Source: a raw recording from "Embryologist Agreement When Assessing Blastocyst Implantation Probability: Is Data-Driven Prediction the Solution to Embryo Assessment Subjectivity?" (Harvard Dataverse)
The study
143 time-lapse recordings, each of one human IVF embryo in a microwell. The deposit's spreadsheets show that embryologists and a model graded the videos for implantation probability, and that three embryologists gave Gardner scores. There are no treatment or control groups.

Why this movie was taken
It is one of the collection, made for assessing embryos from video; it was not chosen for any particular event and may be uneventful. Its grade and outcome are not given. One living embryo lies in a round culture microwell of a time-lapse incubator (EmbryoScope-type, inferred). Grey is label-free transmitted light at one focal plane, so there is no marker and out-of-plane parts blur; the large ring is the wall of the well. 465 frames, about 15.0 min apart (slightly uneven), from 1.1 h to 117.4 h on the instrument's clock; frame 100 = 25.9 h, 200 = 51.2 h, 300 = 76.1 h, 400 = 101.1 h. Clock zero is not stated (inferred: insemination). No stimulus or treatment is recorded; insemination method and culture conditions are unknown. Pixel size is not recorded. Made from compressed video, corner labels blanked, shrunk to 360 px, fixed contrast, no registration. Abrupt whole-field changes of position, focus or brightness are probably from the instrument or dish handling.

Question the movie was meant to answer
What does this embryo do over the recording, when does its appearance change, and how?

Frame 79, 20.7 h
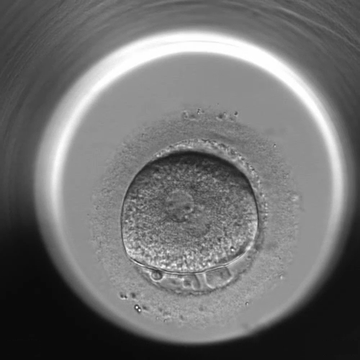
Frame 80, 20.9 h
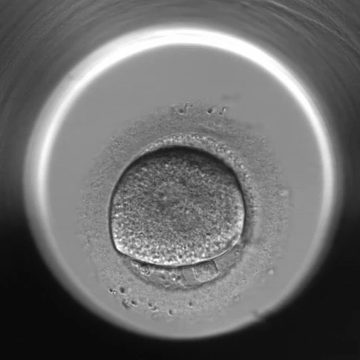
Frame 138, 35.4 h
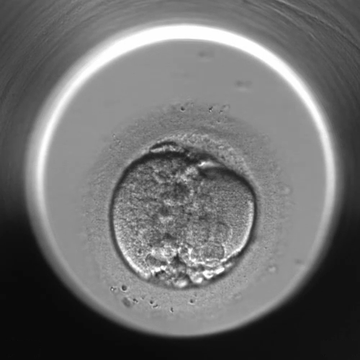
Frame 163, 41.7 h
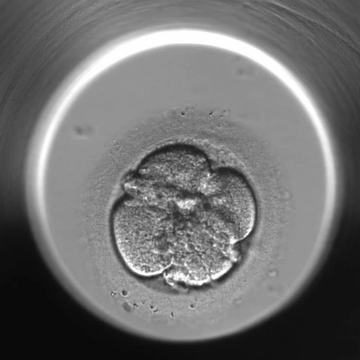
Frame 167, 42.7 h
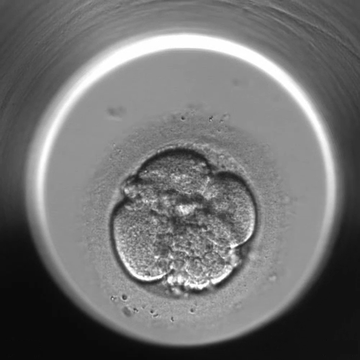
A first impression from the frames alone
Apparent three-part first cleavage resolves to two similar-sized cells: possible reverse cleavage. At 27.7 h the frames show three profiles: a crescent-shaped cell, a granular mass overlying it and a smaller smooth lobe. The notch becomes shallow from 30.7 h, and by 37.4 h two cells of similar size face across one cleft. Cytokinesis may have begun along extra furrows and then regressed, or a large cytoplast may have fused back. In other embryos, such regression can leave more than one nucleus in a cell, which would link this to the round outlines seen later in one cell. Overlap of two cells and fragments in one focal plane is the simpler account.

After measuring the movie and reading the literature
Apparent three-part cleavage is two overlapping cells
Just after its first division this human embryo seems to have three parts, but the frames before and after best fit only two large cells plus small fragments: the cells roll and overlap in the view, then settle side by side and each divides in two.

The test that would decide this, other focal planes, cannot be run; what follows concerns one embryo in one plane.

The reported appearance is real. For roughly four hours after first cleavage the embryo shows a crescent, a granular centre and a smooth notched lobe, and later only two similar cells. The drop from three to two is best explained by projection.

The decisive images lie at the start. At frame 100 one straight cleft separates a left and a right cell with small fragments along it; at frame 102 two rounded cells lie side by side. They then roll. Between frames 103 and 108 the right cell's dark rim moves left across the left cell's area, while the left cell's edge appears as a thin arc over the right cell. On this reading the crescent and the lobe are the uncovered parts of the two cells, the granular mass is where they overlap, and the notch is where their outlines cross. Over frames 108-117 the covered rim is darker than all 20 granular-zone traces in 6 of 6 columns. It can be followed in place to frame 139 in only 2 of 6, and one or more zygote traces were as dark, so this evidence is supportive and not conclusive. At frames 147-150 the left and then the right cell cleaves, giving four. Drift, brightness and focus do not explain the change; viewing two stacked transparent cells in one plane does.

The other movies act as controls. Three of three show overlap of the first two cells: strongly and for over ten hours in VMXN_793, with fragments in JUBU_52, mildly in RYUT_1198. None showed fusion of large cells in the frames sampled.

Two or three round outlines lie in the right cell from about frame 112 and are gone at frame 148, just before it divides. Multinucleation is plausible but untested, and is common without being evidence of fusion (PMC4074839).

Rolling of the first blastomeres with fragments is described as 'twist-and-crumble' in about a quarter of embryos (PMC6521525). Overlap as a source of recognition error is also known (PMC4122070, abstract). Reverse cleavage is reported in a quarter of biopsied blastocysts (PMC9356443), but this event is not a good example of it. The dataset record is silent on the event and the source paper was not found. Several automatic measurements failed and are not used. Uptake of small fragments remains possible.

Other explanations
1. Reverse cleavage, an extra furrow begun and regressed (about 4%). For: the notch shallows, and part of the inner rim is lost by about frame 120. Against: frames 100-102 already show two cells, and the notch lies where their outlines meet.
2. A large cytoplast or third cell fusing back (about 3%). For: three profiles. Against: no third closed outline of that size at frames 100-104; later count 2 -> 4, although a non-nucleated piece would not change that count.
3. Resorption of small fragments into a blastomere (about 30% as an addition to overlap, not exclusive). For: round outlines at frames 100-108 become less distinct. Against: fragments remain at the margins to frame 146 and could simply have moved. Not testable in one plane.
4. Instrument or focus artefact (<2%): drift at most 0.1 px, steady background.
5. Round outlines in the right cell: multinucleation is plausible (about 55%, no chromatin marker). Two or three outlines lie there from about frame 112 to 147 and are gone at frame 148, just before that cell cleaves. Fragments over the cell are the alternative. Fusion is not needed to explain them.

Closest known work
Nearest, opened: PMC6521525, blastomere movement after first cleavage in 966 embryos; 'twist-and-crumble', rolling followed by fragment generation, in 23.7%, mean duration 5.36 h. Same: rolling first blastomeres with fragments. Differs: it does not discuss, in the text read, rolling looking like a third cell. What is left as new: nothing beyond one illustrated case of that misreading.
PMC9356443 (opened): reverse cleavage (blastomere fusion or failed cytokinesis) in 25.9% of biopsied blastocysts, eleven focal layers. The proposed event, so not rare; not what is best supported here.
PMC4074839 (passages read): reverse cleavage 7%, multinucleation 25%.
PMC4122070 (abstract only): transparency and overlap of blastomeres hinder recognition from a single image; day 3.
PMC11180787, PMC5575028 (abstracts only): tripolar or direct first cleavage.
PMC8713988 (abstract only): two-cell shape dynamics.

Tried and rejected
Automatic silhouette and notch depth: jumped to internal arcs. Ellipse fit of the hidden cell: unstable. Block matching: central correlation too low to test shared motion. Horizontal edge tracing: lost the edge. My first claim that the covered rim is continuous from frame 106 to 139 came from the column x=180; the six-column test supports it firmly only for frames 108-117, so it was narrowed. The positive control, VMXN_793's visible covered rim, gave -26 and -28 with the same tracker, but it also jumped by up to 8 px.

